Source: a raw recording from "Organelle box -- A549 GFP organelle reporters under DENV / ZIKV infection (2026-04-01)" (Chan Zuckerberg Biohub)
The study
Live A549 human lung adenocarcinoma cells, each well carrying one GFP-tagged organelle marker (SEC61B, TOMM20, EEA1 or CLTA), were imaged in 3D every 6 h on a spinning-disk confocal, uninfected or after dengue or Zika virus was added. The collection allows organelles and cell shape to be compared between conditions.

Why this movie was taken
It is one of 16 Zika fields with the TOMM20 marker (wells B5 and B6), here from well B5; it was not chosen for what it shows. Left: GFP-TOMM20 (mitochondrial outer membrane), a maximum projection that may not span the whole cell depth, gamma 0.7, brightest parts may saturate. Right: label-free phase of the same field, one plane. Four frames at 0, 6, 12 and 18 h after the first; 0.352 µm per pixel. Filming began a few hours after virus was added; exact delay and dose are not given. No channel reports which cells are infected. Cells can move, divide or detach unseen between frames. Contrast is fixed; bleaching, drift and focus are uncorrected. Fields of one well may overlap and are not independent replicates.

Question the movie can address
Do mitochondrial distribution and form, cell shape or cell number change over 18 h in a Zika-exposed well, and how does this compare with uninfected and dengue wells?

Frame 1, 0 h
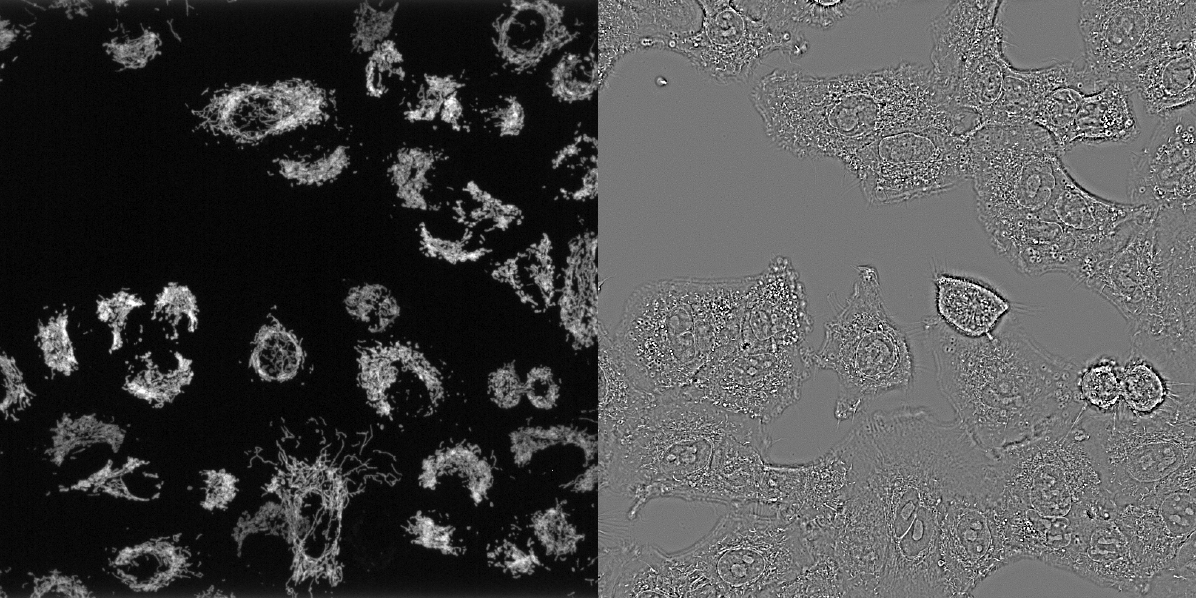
A549 cells are epithelial-like lung carcinoma cells that spread into flat, loosely joined sheets. GFP-TOMM20 marks their mitochondrial outer membrane, where TOMM20 helps receive proteins for import. Motors carry mitochondria along microtubules, while fission and fusion set their length. Zika virus replicates on ER membranes, which contact mitochondria, and the outer membrane also carries MAVS, the adaptor that relays viral-RNA sensing to interferon. In other work Zika fragmented mitochondria in neural stem cells by 24 h, although elongation has been reported in Huh7 cells (both in PMC7785723), so the movie asks which changes, if any, appear here.

Some hours after exposure, most cells remain spread and attached, with distinct nuclei and open substrate between cell groups. Their mitochondria are mostly gathered beside the nucleus in crescents or rings of short, crowded tubules, leaving much of the outer cytoplasm sparsely filled. A few large, flat cells differ. One, with two abutting nuclei, extends long, separate tubules toward its edge, and the large cell bordering the main gap holds a looser network of tubules, so form already varies between neighbours. TOMM20 level varies too, down to one cell that is almost unlabelled. Two rounded, touching cells of similar size are probably daughters of a recent division, and a compact, phase-dense cell nearby may be poorly spread, entering division or stressed. None of these forms identifies infection: perinuclear clustering may be ordinary here, and without a pre-virus frame this is only the starting point.

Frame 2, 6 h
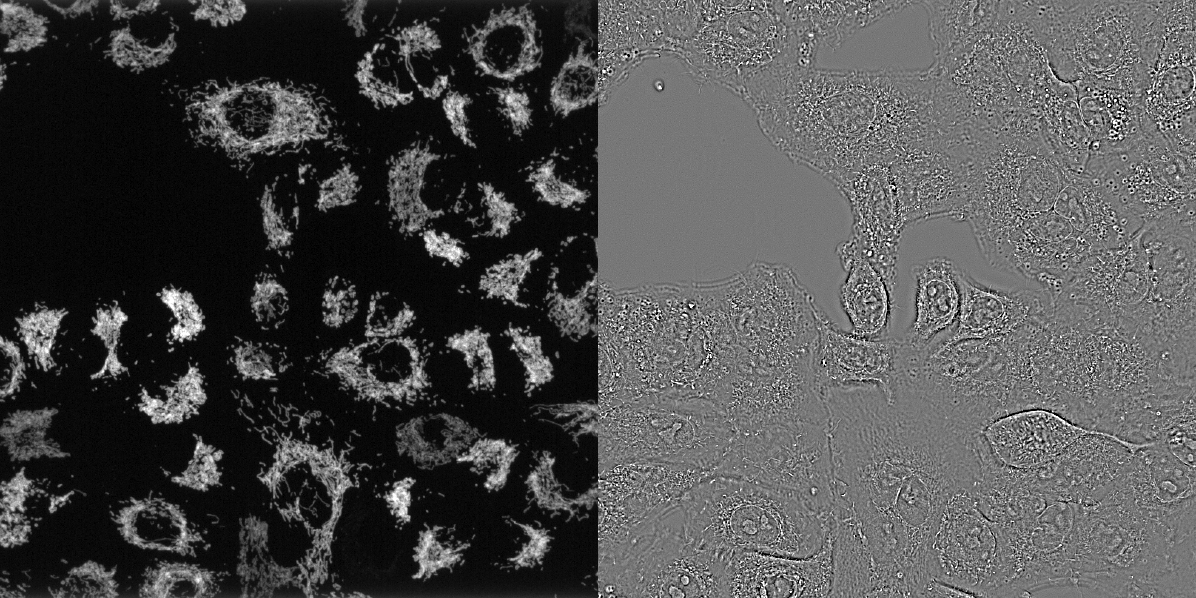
The culture is still spreading and dividing, with no visible wave of cell loss. The paired daughter cells have flattened into the sheet, each with a dense perinuclear mitochondrial cluster, as expected when adhesions re-form after mitosis. Where the compact, phase-dense cell stood, two small neighbouring cells now lie, so it was probably preparing to divide rather than dying. The single cell with a cage-like mitochondrial ring, and another beneath the large cell at the gap, also seem to have been replaced by pairs, although none of these divisions was caught. A dim-TOMM20 cell in the lower sheet may be starting one: it has drawn up into a thick lens with a trailing process, its nuclear outline and nucleoli are no longer visible, and its mitochondria ring the pale centre. Other cells have extended across several gaps, partly joining the upper and lower groups, and open substrate has fallen from about 24% to 13% of the field.

Mitochondria remain heterogeneous: the broad, flat cell keeps long peripheral tubules and the large gap-bordering cell has spread its tubules slightly wider, while many neighbours hold compact crescents, some now packed with shorter, thicker-looking rods. Those rods could reflect fission or swelling, but crowding and focus could look the same. Neither uniform elongation nor fragmentation has emerged, so any Zika effect on form is early, confined to some cells or absent.

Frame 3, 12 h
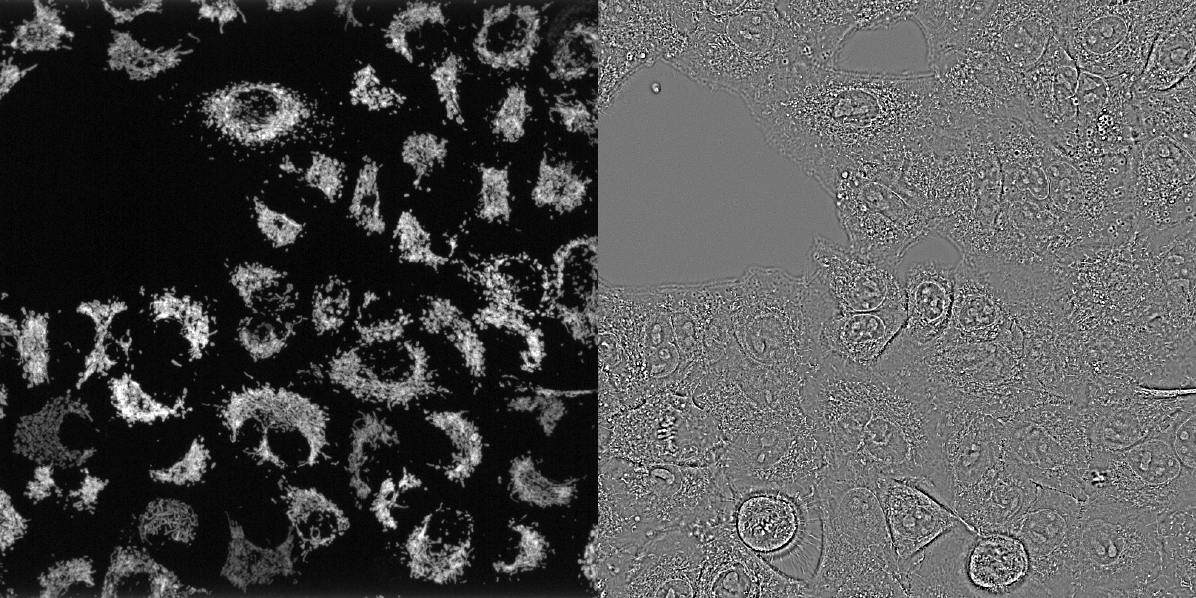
A few large cells draw in and shorten their mitochondria, while division continues and the culture stays attached. The broad cell with long peripheral tubules appears to have moved up the sheet and gathered them into a dense cap over its two nuclei, the same abutting pair it carried before. The large cell bordering the main gap has likewise exchanged long tubules for short rods and dots. Increased fission or reduced fusion, with inward transport, would produce this. Zika is one possible cause, but crowding, culture stress or repeated imaging could do the same. The change is not field-wide: the resolvable mitochondria of the whole field are only marginally shorter than at the start, and the small central cells already had short rods.

In the lower left sheet a dim-TOMM20 cell is probably in mitosis without fully rounding. It had a nucleus and a tubular network 6 h ago; now the nuclear outline is gone, a banded, plate-like structure crosses its centre, and its mitochondria are separate short pieces around a cleared area, as expected when mitotic kinases drive fission (PMC8595210). Two cells near the lower edge have rounded up. One keeps tubules scattered through its body and what look like retraction fibres, suggesting mitosis. The other has almost no TOMM20 signal of its own; it is probably the nearly unlabelled cell that lay there earlier, and could be dividing or detaching. Neighbours have narrowed the smaller gaps, although the largest remains open, so spreading continues without widespread cell loss.

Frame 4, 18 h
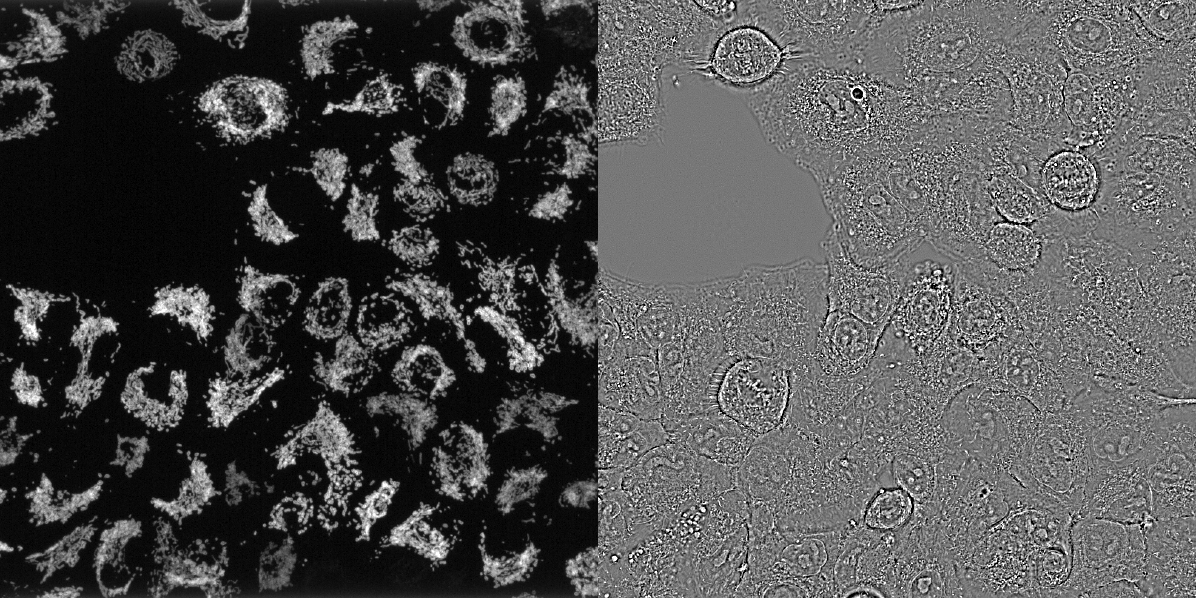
The sheet is still closing and dividing. Cells have filled the small upper gap and narrowed the largest by about a seventh since 12 h, and neither rounded cell from 12 h remains in place. The flat, plate-bearing cell is also gone; two small cells with nuclei and equally dim TOMM20 lie on either side of its site and are probably its daughters. In the upper sheet, two compact, touching cells of equal size and TOMM20 brightness look like another fresh pair. New rounded cells stand at the gap and in the upper sheet. Their mitochondria surround a paler centre; one retains retraction fibres and the other has a plate-like internal band, both favouring mitosis. A partly rounded cell has probably reached mitosis too: its mitochondria form a horseshoe around a cleared centre crossed by a beaded, chromosome-like band.

Short rods and ovals fill many cells, but a dim cell below the gap keeps long tubules, so do the mitochondria of the round cell at the gap, and the field as a whole has not fragmented. The large gap-bordering cell has drawn its network closer still around an indented nucleus. In a small rounded cell near the lower edge, well-separated ovals could reflect the fission known to accompany mitosis, or stress. One blebbed and one vesicle-rich cell could be stressed or infected, but vesicle-bearing cells were present from 0 h and without an infection marker neither can be assigned. By 18 h there is no broad cell loss or uniform mitochondrial response.

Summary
A549 cells spread by pushing out lamellae, and before dividing they usually round up, which partly redistributes their mitochondria. Motors and the balance of fission and fusion set mitochondrial position and length. At 0 h most cells were spread with perinuclear TOMM20 clusters, a few carried long tubules, and two touching round cells were probably fresh daughters. By 6 h that pair had flattened and pairs of small cells stood where three single cells had been, so division probably continued unseen. Cells also bridged several gaps. By 12 h the broad, apparently binucleate cell had moved and gathered its tubules into a perinuclear cap, and the cell bordering the large gap held short rods. Two cells had rounded up, and a flat, dim cell showed a mitotic-looking plate with fragmented mitochondria. By 18 h probable daughters flanked that cell's site, another fresh-looking pair and new mitosis-like cells stood elsewhere, and the largest gap was the only substantial one left. One cell was blebbed and one vesicle-rich, but the sheet stayed largely attached.

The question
This movie answers it partly. Mitochondrial form and distribution changed in single cells, mainly between 6 and 12 h, when long peripheral networks shortened or drew inward. The field as a whole hardly changed: resolvable mitochondrial pieces had a median length near 1.4 to 1.8 µm in every frame, a coarse measure because crowded clusters cannot be resolved. Cell shape changed through spreading, bridging and transient rounding, and open substrate fell from about 24% to 9% of the field. Cell number rose, from about 40 to 58 mitochondrial clusters counted by eye, with no broad cell loss; movement across the field edges adds to that count. Five other fields seen for comparison (one uninfected, two dengue, two Zika) also closed their gaps and gave overlapping piece lengths, and the uninfected field also had compact crescents, thick short mitochondria and vesicle-rich cells. Such forms are therefore not specific to Zika. One usable uninfected field and no infection marker cannot exclude a small effect or one confined to some cells.

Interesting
1. The cell bordering the large gap kept a spread margin while its TOMM20 network contracted around the nucleus, its brightness-weighted radius falling from about 15.5 µm at 6 h to 10.6 µm at 18 h, and its phase-dense granules also gathered there. Inward transport may be uncoupled from cell retraction, perhaps through dynein, stress or infection. In A549 cells infected with West Nile virus, most mitochondria condensed beside the nucleus with the viral replication vesicles by 30 h but not at 16 h, and Zika vesicles cluster similarly (PMC13288479). I am fairly sure of the contraction and unsure of its cause. Faster imaging, a microtubule label and later viral-protein staining of the same cell would test it.

2. The large gap closed unevenly: most of its lower margin moved less than about 4 µm from 6 to 18 h, while a cell advanced about 25 µm from the upper left, nearly all after 12 h. Closure may depend on a few motile cells more than on a uniform front. I am fairly sure of the pattern. Tracking with and without division blocked would separate migration from proliferation.

3. TOMM20 brightness differed strongly between neighbours in all four frames, and probable daughters resembled each other: two dim cells flanked the site of the dim mitotic cell. This could reflect tagged-protein expression, cell thickness or mitochondrial mass; inherited expression level seems likeliest, but I am unsure. Full-depth stacks with a second mitochondrial stain and lineage tracking would show whether dimness is inherited.

